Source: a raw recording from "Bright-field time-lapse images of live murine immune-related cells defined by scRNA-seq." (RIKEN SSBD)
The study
The depositors filmed single live mouse cells, then isolated each with an automated cell picker and assigned its type by single-cell RNA sequencing. One set covers three cell lines (T cell, leukemia, hematopoietic progenitor); the other covers primary blood CD4+ T, CD8+ T and B cells.

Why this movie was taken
It is one of many recordings in a collection pairing label-free images with sequencing-defined cell type, and was not chosen for any event. It shows one cell typed as the T cell line; the three lines were apparently imaged as a mixture (inferred from the file name). Greyscale bright field, 20x objective, one focal plane; there is no reporter, and brightness depends on optics and focus. 30 frames, 1 min apart, 0 to 29 min. The field is 32 x 32 µm, enlarged 4x (bicubic) from 100 x 100 pixels to 0.08 µm per pixel, so fine detail is limited; contrast is fixed. The crop seems re-centred on the cell each frame (inferred), so travel across the dish cannot be read. Any other cell in view is of unknown type. No treatment or control is recorded; medium, temperature and substrate are unknown.

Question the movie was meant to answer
What do the outline, size, internal texture and optical appearance of this cell look like over 29 min, and do they change?

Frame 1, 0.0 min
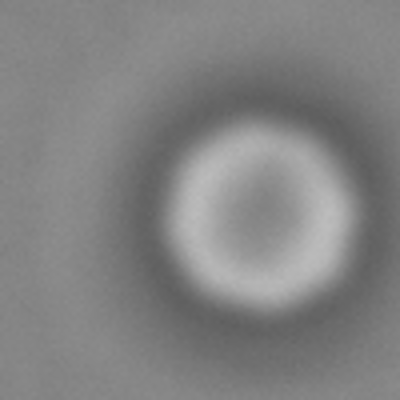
The subject is a single live mouse cell, assigned by sequencing to a T cell line. Lymphoid lines of this kind generally grow in suspension. A contractile actomyosin cortex under the plasma membrane, acting against internal pressure, rounds the cell, while a large nucleus fills most of the interior and leaves a thin shell of cytoplasm. Activated or adherent T cells can break this symmetry by polymerising actin into a leading edge and contracting a rear uropod, and a weakened cortex can let blebs swell out. Dividing cells round up, and dying cells may shrink, bleb or swell. With no stimulus recorded, the movie asks which of these behaviours, if any, an undisturbed cell shows in 29 minutes.

The cell's true outline cannot be read at the start, because it lies far from focus. Its blurred disc, a bright ring roughly 15 µm across with a duller centre and dark surround, comes from refraction by a thick cell, and such blur would smooth away lobes, blebs or a furrow. The disc shows that one compact cell is present, but neither its size nor its roundness is established, and the duller centre is not the nucleus. Viability and cell-cycle stage remain open.

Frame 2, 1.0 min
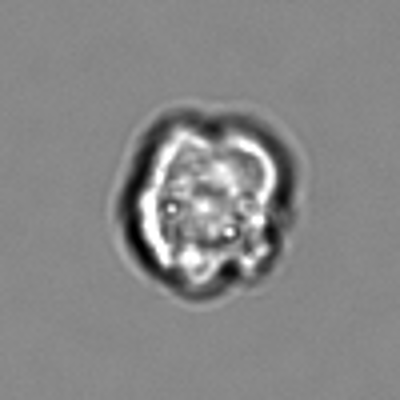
The cell now shows an irregular surface: shallow indentations separate broad lobes, and small knobs crowd one flank. Actomyosin tension and membrane attachment are therefore probably uneven around the cortex, letting pressure push some patches outward while others stay drawn in. The knobs could be blebs or actin-driven ruffles, which differ in how they grow and retract, so one frame cannot separate them. Two indentations lie on roughly opposite sides, but no continuous furrow joins them, so division is not supported.

The interior is granular, with several compact refractile bodies about 1 µm across, plausibly lipid droplets or vesicles; no nuclear boundary is clear. Such texture with surface knobs fits an active cell as well as a stressed or early dying one.

The broad dark-and-bright band around the cell shows that it is nearer focus than at 0 min but not sharply in focus, so its exact size is uncertain and no shape change over this minute can be claimed.

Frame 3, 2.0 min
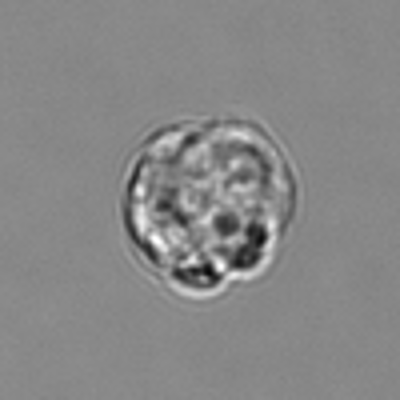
The cell keeps a lobed surface on one flank while the rest of its outline is nearly round, about 13-14 µm across. The knobs there now resolve into two or three smooth, rounded bulges. The notch between the two largest lies about where it did a minute ago, and a cleft persists near the opposite side, so this unevenness lasts at least a minute. Rounded bulges fit blebs, where pressure pushes membrane off a locally weak or detached cortex, somewhat better than thin actin ruffles, but neither growth nor retraction is visible.

The bulges show dark interiors with bright rims, the reverse of most of the cell edge, probably because they sit at a different height. Two refractile bodies have turned from bright to dark with little displacement, so focus changed rather than their contents. The same focus change thins the cell's edge, so neither shrinkage nor rounding can be inferred. Viability stays open.

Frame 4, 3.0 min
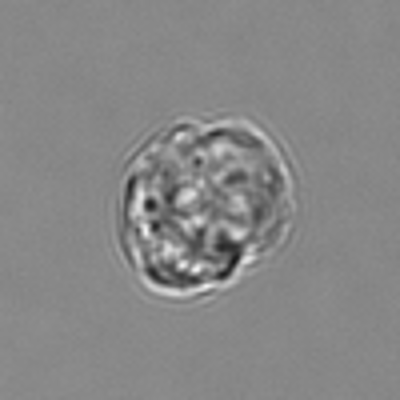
The cell's surface reorganises over this minute without a measurable change in overall size, which stays about 13-14 µm across. The two rounded bulges have given way to one broad, smoother lobe with only a shallow dent in its edge. A paler shelf now lies beside the lobe, where the smaller bulge stood out. Pressure and cortical contraction may have redistributed the bulges: blebs elsewhere are often pulled back within a minute or two as a cortex rebuilds beneath the membrane (PMC4632591). Rolling of a loosely attached cell could also carry them out of profile, and the cleft on the opposite side, still present, has shifted slightly in the matching rotational sense.

Two compact dark bodies lie under 2 µm apart near one flank. The earlier pair was about 5 µm apart, so at most one of these, displaced by about 1 µm, is likely to be the same body; focus has changed again. The shelf could be thin cytoplasm or out-of-focus membrane. Bleb retraction and cell death both remain unproven.

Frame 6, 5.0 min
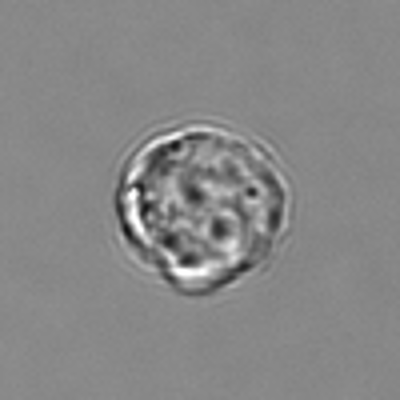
The cell keeps remodelling its margin while its overall size holds at about 13-14 µm. The cleft fades by 4 min and is gone from the profile at 5 min, and the pale shelf shrinks. Between 4 and 5 min a smooth cap about 1-1.5 µm high appears beside the earlier broad lobe, and a thin crescent of similar appearance lines the neighbouring flank. Both look clearer than the granular interior, as expected if cytosol flowed ahead of organelles into blebs where the cortex is weak or detached. Their reversed edge contrast shows that height or focus also contributes, so bleb growth is probable, not proven.

A ring-like body 2-3 µm across, perhaps a vacuole or nucleolus, and a compact dark body both stay nearly in place from 4 to 5 min. Large-scale rolling therefore explains this last surface change poorly, although it remains possible for 2-3 min. Active blebbing and early stress still look alike here.

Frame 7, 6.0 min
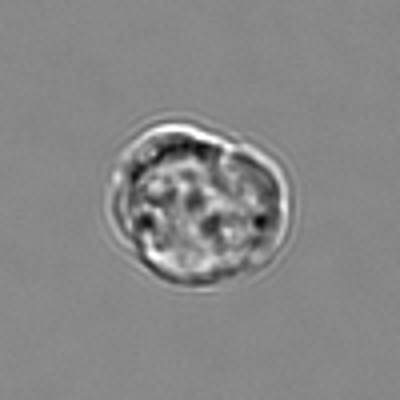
The cell continues to remodel its cortex: the narrow cap has become part of a broader, lower bulge, while a new shallow notch on the opposite flank separates two wide lobes. Overall size has barely changed, though the outline is slightly more oval, about 14 by 13 µm. Uneven actomyosin tension probably holds the membrane in at the notch and lets pressure spread the bulges. A granule-poor rim, about 1.5-2 µm deep, lies beneath one lobe and could be a shallow bleb, but its dark inner band may be partly optical.

Some turning may contribute: if matched correctly, two peripheral dark bodies and the notch beside the cap have shifted about 2 µm in the same rotational sense. The ring-like body moved less and lost its clear ring, so the cell may have partly turned or its contents rearranged. Simple in-plane turning would not create the new notch, because no matching indentation was visible at 5 min. Neither division nor death is supported.

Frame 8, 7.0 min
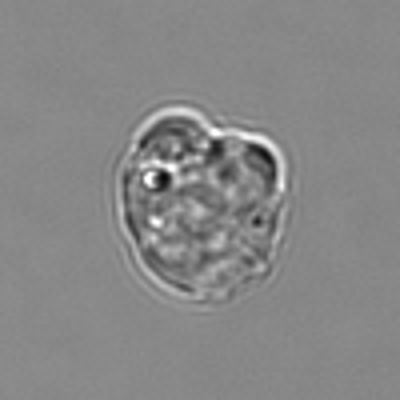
The cell breaks its near-round symmetry: a rounded lobe about 6 µm wide now stands roughly 2 µm beyond the neighbouring shoulder, and the shallow notch beside it has deepened. The long axis has turned by 80-90°, to about 15.5 by 14 µm, and the projected area is about a tenth larger than a minute ago. The earlier side bulge flattens, so local cortical contraction probably pushed cytoplasm from one region to another; flattening or tilting could expose more area at constant volume, so one frame is not evidence of swelling. Granules occupy the lobe's base beneath a clearer outer rim, so it is more than an empty membrane blister; a large bleb filling with cytoplasm or an actin-driven lobe would both fit.

The opposite margin is now ragged with small knobs, hinting at front-rear polarity, but one frame cannot establish it. A paired bright-and-dark body, possibly a vacuole or two droplets, appears near the lobe's base; its origin is uncertain because focus changed. A small dark body on the far flank hardly moved, which argues against simple in-plane turning, though tilting remains possible. The one-sided notch does not indicate division.

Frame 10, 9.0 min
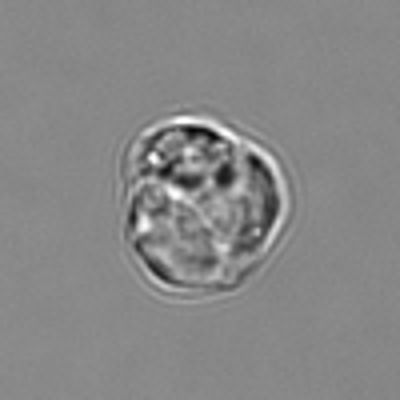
The cell draws its protruding lobe back into a more compact body, about 14 by 13 µm. At 8 min the lobe broadens and its notch becomes shallower; by 9 min the notch is almost gone. Renewed cortical contraction probably pulled the lobe in, with granular cytoplasm now filling it, although tilting could also lower its profile. The projected area returns to its 6 min value, so the larger profile at 7 min was a passing flattening or tilt rather than lasting swelling. Blebs in T cells depleted of Arp3 are about 3 µm across and grow and retract in under a minute (PMC7028084); this lobe was about twice as wide and stood out in two frames a minute apart, so it is probably more than a single small bleb. The ragged opposite margin is mostly smooth by 8 min, so the hint of front-rear polarity at 7 min was not sustained.

Inside, granules and dark bodies crowd the former lobe, while the rest looks smoother. That contrast might mean the nucleus occupies the smoother region and organelles sit to one side, but no nuclear envelope is identifiable. At 9 min a thin bright line crosses this region, running from near a new shallow flank indentation toward a small corner on the opposite margin. It could be a surface crease or a nuclear fold; without narrowing of the cell, it is not evidence of cytokinesis.

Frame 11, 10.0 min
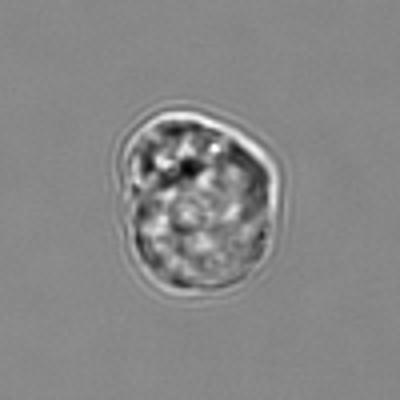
The cell smooths its margin and lengthens slightly, to about 14.5-15 by 12.5 µm, while its organelles stay gathered at one end. The small corner opposite the granular end is gone, and the neighbouring bulging flank has flattened. Cortical tension has probably evened out there and pushed cytoplasm along the long axis, although tilting could produce a similar profile. The shallow indentation on the other flank persists without deepening, so there is still no sign of furrowing.

The bright line across the cell has vanished, leaving mottled texture. This favours a transient surface crease over a lasting nuclear fold, but a small focus shift could hide either. The granules and dark bodies still crowd the former lobe, though individual bodies cannot be matched confidently. Organelles in T cells often cluster around the centrosome beside the nucleus, which might explain an asymmetry that outlasts the lobe. A faint rounded structure near the centre could be a nucleolus or vacuole.

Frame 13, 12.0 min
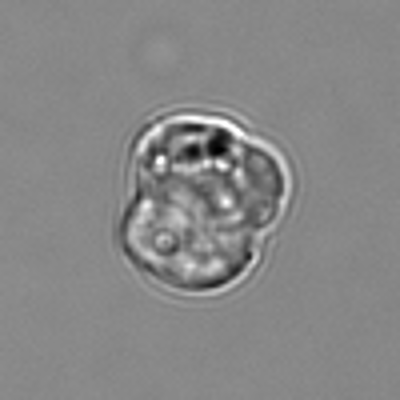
The cell abandons its brief smooth phase and becomes three-lobed, again without clear swelling: it measures about 14.5 by 13.5 µm. At 11 min a dark crescent lines one flank and a notch appears at its end. By 12 min that flank carries a smooth, granule-poor bulge about 7 µm long and 3 µm deep, bounded by a second notch. Cytosol was probably squeezed into a broad bleb where the cortex yielded, while organelles stayed behind its base; focus also shifted, so the crescent may not be the same pocket.

Dark bodies and granules remain in the end cap. At 11 min a curved border separates them from a smoother, rounded region, strengthening the idea of a nucleus displacing organelles, though no envelope is resolved. A ring-like body about 2 µm across becomes clear at 12 min, possibly a vacuole or nucleolus; continuity with earlier rings is uncertain.

The opposite flank, nearly smooth at 11 min, is now indented. These unequal notches look like local contraction between bulges, not a cleavage furrow. The alternation of smoothing and bulging suggests continuing cortical activity, but does not exclude stress.

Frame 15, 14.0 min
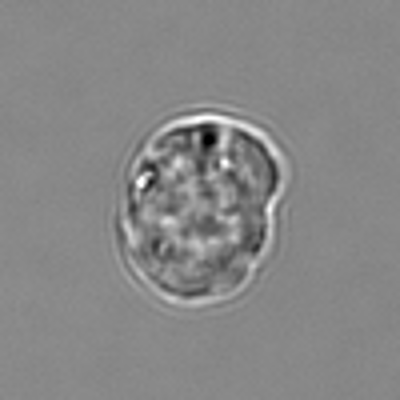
The cell partly evens out its surface again, merging the broad bulge with the end cap into a longer oval, about 16 by 13 µm. The notch on the far flank and the one between cap and bulge are largely smoothed out by 13 min; the bulge's other notch persists to 14 min, about 2 µm nearer the cap. The cortex has probably rebuilt beneath the bleb, and tension has drawn in the flanks while cytoplasm spread along the long axis. Some turning may help, since this notch, a refractile body and a dark body shift in the same sense, but by unequal amounts.

The ring-like body stays within about 1 µm while changing to a bright spot, then a patchy mark, so a height or focus change probably altered its appearance. Organelles still mark the cap, but mottling now fills the smoother region and its border is lost, which weakens the proposed nuclear boundary. The remaining one-sided notch does not indicate division, and reversible remodelling without sustained swelling or shrinkage gives no evidence of death.

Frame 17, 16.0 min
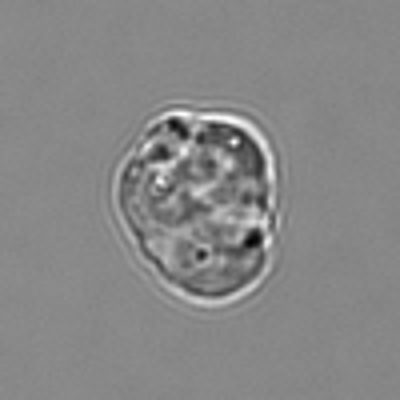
The cell goes on shifting contractile tension around its cortex, and keeps its size at about 16 by 13 µm. By 15 min the flank notch opens into a nearly straight edge and the end opposite the organelle-rich cap tapers. By 16 min that end is broad and round, the shoulder above the old notch has flattened, and the cap flank bulges outward. Local contraction probably squeezed cytoplasm between these regions, though tilting could contribute.

Granules near the cap shift about 2 µm one way and then partly back, assuming they are matched correctly, while a dark body on the notched flank hardly moves. The contents therefore rearrange or tilt rather than turning as a rigid unit. A granule-poor crescent at the shoulder, bordered by a curved band at 15 min, could be a refilled bleb, but it holds a refractile body.

At 16 min a small new crease beside the flank body and a shallow dent opposite leave a slight waist. Without a continuous furrow, this is not evidence of division.

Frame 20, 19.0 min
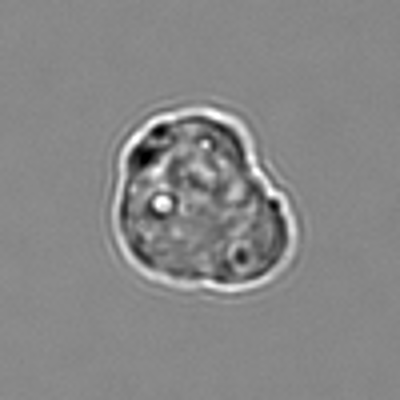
The cell first pinches and relaxes its cortex, then turns almost as one body. At 17 min the flank crease sharpens into a notch with a bright line running inward, then flattens by 18 min. A fold drawn in by local actomyosin contraction fits this better than a cleavage furrow, which normally keeps tightening.

Between 18 and 19 min, two refractile bodies, the notch-side dark body and the opposite dent all shift in the same rotational sense by roughly 20-30°, assuming they are matched correctly. Unlike at 14-16 min, this supports largely in-plane turning of a weakly attached cell, driven perhaps by uneven cortical forces or by fluid motion. Turning accounts for much of the new lobe position, but the flank between the upper and side lobes also becomes more concave, so some remodelling continues.

One refractile body now looks about 1.5 µm wide, plausibly a lipid droplet or vacuole; a height change could explain its apparent growth. Overall size is similar, with no evidence of division or death.

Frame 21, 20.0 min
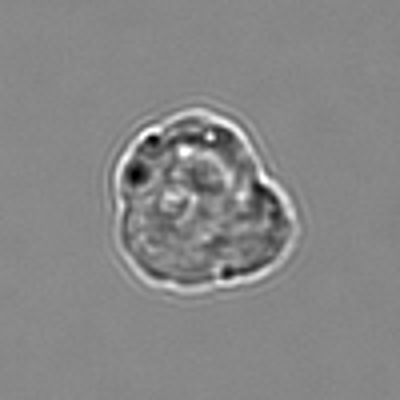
The cell keeps redistributing cortical tension without a clear size change, staying about 15 µm across. The broad concave flank between the upper and side lobes partly fills out, leaving a narrower notch, and the side lobe becomes more angular. Shallow new dents also break up the margin. Contraction is therefore probably local and uneven, with cytoplasm filling one stretch of cortex as others draw in.

The two dark peripheral bodies and the notch opposite the upper lobe shift about 1-2 µm in the same rotational sense as over the previous minute, by unequal amounts. Modest turning is plausible, but deeper contents do not follow as one unit. The large refractile body loses its bright core, and a patchy mark about 2 µm wide now lies nearby; if it is the same body, height or focus explains its apparent growth at 19 min better than enlargement.

A curved border now partly encloses a duller region 3-4 µm wide, possibly a vacuole, nuclear fold or nucleolus. It is too small to outline the whole nucleus. No furrow or sustained swelling appears.

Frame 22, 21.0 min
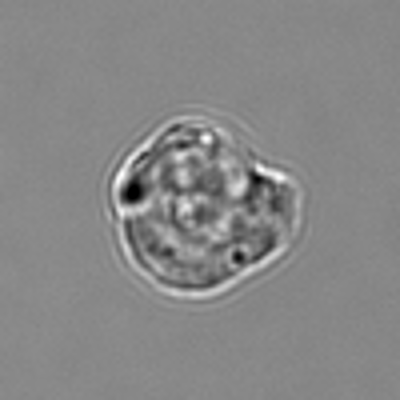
The cell deepens the notch between its upper and side lobes and flattens the flank below the side lobe, while staying about 14.5-15 µm across. Contractile cortex probably drew these regions inward, keeping the side lobe angular, while tension evened out along the opposite lower margin, where the shallow dents have smoothed away. The upper lobe's border beside the notch has become faint, so tilting may exaggerate the deepening.

The notch, the large dark peripheral body and the dark body near the lower flank all shift in one rotational sense, the two bodies by about 1.5 µm. The refractile body in the upper lobe moves much less, so modest turning is probably combined with deformation rather than rigid rotation.

The curved border seen at 20 min has dissolved into coarse mottling, which weakens its reading as a stable vacuole or nuclear fold. The large dark body looks broader, but a height change could explain that. No division furrow or sustained swelling appears.

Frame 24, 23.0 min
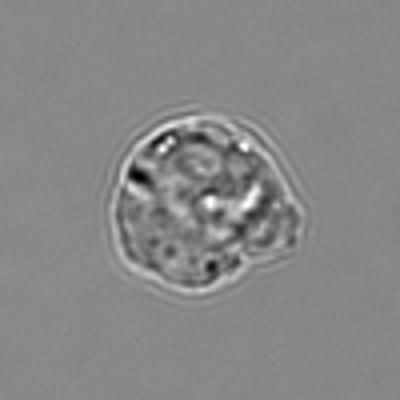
The cell swaps one contracted stretch of cortex for another while turning back, and stays about 15 by 14 µm. The notch between upper and side lobes shallows at 22 min and is nearly filled by 23 min. Meanwhile the opposite shoulder of the side lobe, flat at 21 min, draws in to a distinct notch. Cortex probably relaxed on one side, letting cytoplasm spread, and contracted on the other.

The upper refractile body and the lower dark body shift by about 30° in one rotational sense, the side lobe by about 20° and the large dark peripheral body by only about 10°, if matched correctly. This sense is opposite to the turning between 18 and 21 min, which suggests that a weakly held cell rocks to and fro rather than rolling steadily. Turning accounts for much of the lobe's movement, but not for the new notch, and the unequal angles mean the cell also deforms. An oblique bright band inside the former notch could be a remaining fold.

The large dark peripheral body fades at 22 min, then returns as a paired dark-and-bright streak, so it may be a membrane crease rather than an organelle. A ringed oval about 3 µm wide appears, possibly a nucleolus or vacuole. The one-sided notch does not support division.

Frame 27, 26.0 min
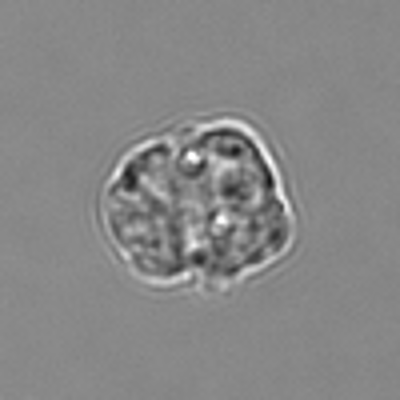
The cell pulls its side lobe back into the body, then tightens two opposite stretches of cortex, leaving a two-lobed outline of about 15 by 13.5 µm. The lobe flattens and blurs at 24 min. By 25 min it has merged with the flank, and a low bulge lies between two notches on the lower margin. By 26 min only a faint knob of that bulge remains. One of its notches has sharpened and a new one faces it, narrowing the cell to about 11 µm.

This is the most furrow-like shape so far, but the lobes are unequal and the upper notch is no more than a minute old. Earlier notches relaxed within minutes, so local contraction remains likelier than cytokinesis; continued narrowing would change that.

Two refractile bodies shift 1.5-2 µm while the large dark peripheral body moves less, which favours deformation or tilting over rigid turning. One now looks ringed, plausibly a droplet or vacuole. The ringed oval noted at 23 min is lost by 24 min, weakening its reading as a lasting nucleolus or vacuole.

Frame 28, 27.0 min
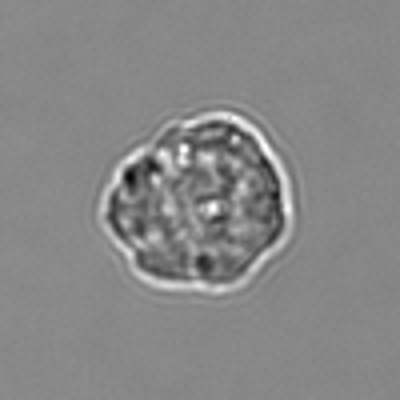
The cell relaxes both sides of its waist within a minute, so the two-lobed shape at 26 min was a passing contraction, not progressing cytokinesis. The lower notch is reduced to a faint dent, and a smooth, low bulge fills the upper one, leaving a shallow notch about 2-3 µm further along the margin. The former waist widens from about 11 to 13 µm, while the cell stays about 15 by 14 µm. Local actomyosin probably slackened there and let cytoplasm flow back, while the lower flank of the larger lobe straightened and a small dent opposite it sharpened.

The large dark peripheral body hardly moves, the lower dark body shifts about 0.7 µm and the central refractile body just over 1 µm, if matched correctly. This fits deformation or tilting better than rigid turning. The ringed refractile body now appears as two adjoining bright spots, perhaps two droplets; the thicker, brighter cell edge suggests a focus shift, so splitting cannot be inferred.

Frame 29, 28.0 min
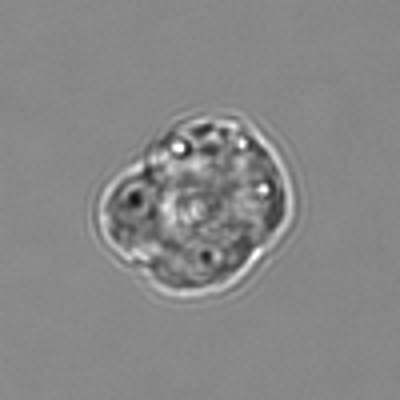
The cell contracts its cortex around the smaller lobe, setting it off more clearly and leaving a longer outline, about 16 by 13.5 µm, without a clear change in overall size. The upper notch opens into a broader concavity about 1.5 µm further along the margin, the lower dent becomes a creased notch, and the neck between them narrows from about 9 to 7-8 µm. Meanwhile the lower margin of the main body rounds out and loses its small dent, as expected if cytoplasm moved into relaxed cortex. The neck joins very unequal parts and earlier pinches reversed, so local contraction remains likelier than cytokinesis.

The large dark body moves nearly 2 µm with the upper notch, whereas the lower dark body and upper refractile bodies move about 0.6 µm in differing directions, so the cell deforms or tilts rather than turning rigidly. The dark body is now compact with concentric rings, favouring a granule or droplet over the crease suggested at 23 min. The paired spots appear as one refractile body, weakening my two-droplet reading; the thinner cell edge indicates another focus shift, which may also explain the lost central body.

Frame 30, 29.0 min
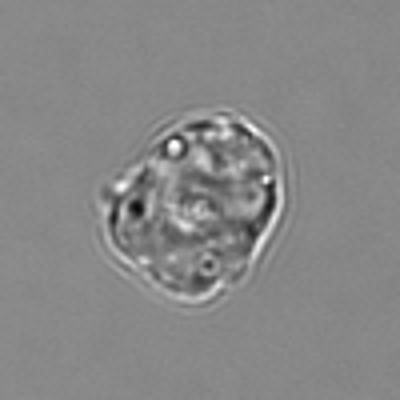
The cell relaxes the constriction around its smaller lobe and absorbs it into an oval body, about 16 by 13 µm. The lower creased notch flattens, the upper concavity straightens and the neck widens by about 1 µm, so this pinch also reversed and was not cytokinesis. Meanwhile a sharp notch and low pale bulge appear on the opposite lower flank, and a blurred knob about 1 µm across stands at the old lobe's edge. The knob could be a small bleb, a ruffle or membrane left folded as the lobe drew in.

Both dark bodies and two refractile bodies shift 0.4-0.9 µm in one rotational sense, if matched correctly, so slight turning is likely. It would carry the margin away from the new notch, which therefore probably reflects fresh local contraction.

Over 29 minutes, the cell repeatedly remodels its cortex without completed division, sustained polarity, or clear swelling or shrinkage. That suggests continuing actomyosin activity, but viability remains untested.

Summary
This T-line cell keeps rebalancing its surface. Contractile actomyosin cortex probably draws in some patches while internal pressure pushes cytoplasm into weaker ones, so bulges and notches come and go within minutes. The circle at 0 min is defocused and does not show the cell's true shape. From 1 to 6 min the cell is lobed and 13-14 µm across, with a probable bleb at 5 min. A lobe stands out at 7 min, when the projected area is briefly about a tenth larger, and is drawn back by 9 min. The margin smooths at 10 min, becomes three-lobed by 12 min and evens out into a longer oval by 14 min. A notch sharpens at 17 min and relaxes by 18 min. The cell probably turns in plane between 18 and 21 min, most clearly at 18-19 min, then turns back by 23 min. A side lobe, angular at 20-21 min, is absorbed by 25 min. Opposed notches make a waist at 26 min that opens at 27 min. A second pinch at 28 min eases at 29 min. No division, lasting polarity or death is seen.

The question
The movie answers this partly. The outline clearly changes: a lobed oval at 6 min, a one-sided notch at 14 min, an angular side lobe at 21 min, and an oval with a small knob at 29 min. Size is roughly steady, from 13-14 µm across early to about 16 by 13 µm at the end. The interior stays granular with compact refractile and dark bodies, but most cannot be followed securely, and no nucleus is resolved. Optical appearance changes most between 0 min and the later frames, through focus. Smaller focus shifts (1-2, 27-28 min) keep texture changes from being read as biology. Of three other cells of this line, one changes outline about as fast from minute to minute and two roughly half as much, so this activity is not unique to this cell. Viability and cell-cycle stage are unanswered.

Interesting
1. The cell pinches on opposite sides and recovers within a minute or so (26-29 min). This could be cortical oscillation independent of cytokinesis. I am confident that the outline reversed, less so of the cause, since tilting may contribute. One-minute sampling can miss whole bleb cycles, which last under a minute in T cells depleted of Arp3 (PMC7028084). Imaging labelled myosin and membrane in 3D every few seconds, with and without a myosin inhibitor, would test it.

2. Granules and dark bodies crowd one end from about 9 to 16 min, after the 7 min lobe has gone, and the stronger internal contrast stays toward that end until about 20 min. The cell may keep an internal axis without a polarised outline, perhaps centrosome and organelles beside the nucleus; in resting lymphocytes actin tethers the centrosome to the nucleus (PMC4802043). Confidence is low to moderate. Labels for DNA, centrosome and mitochondria would test it.

3. The cell's projected area is about 7-10% larger at 21 and 29 min than at 6 min. This could mean slight spreading or swelling, but apparent area rises and falls with the focus-dependent brightness of the cell edge, and allowing for that leaves a drift of only about 5%. Tilt and lobes could produce it, so confidence is low. Volume measurement from z-stacks, with a viability dye and many cells, would settle it.

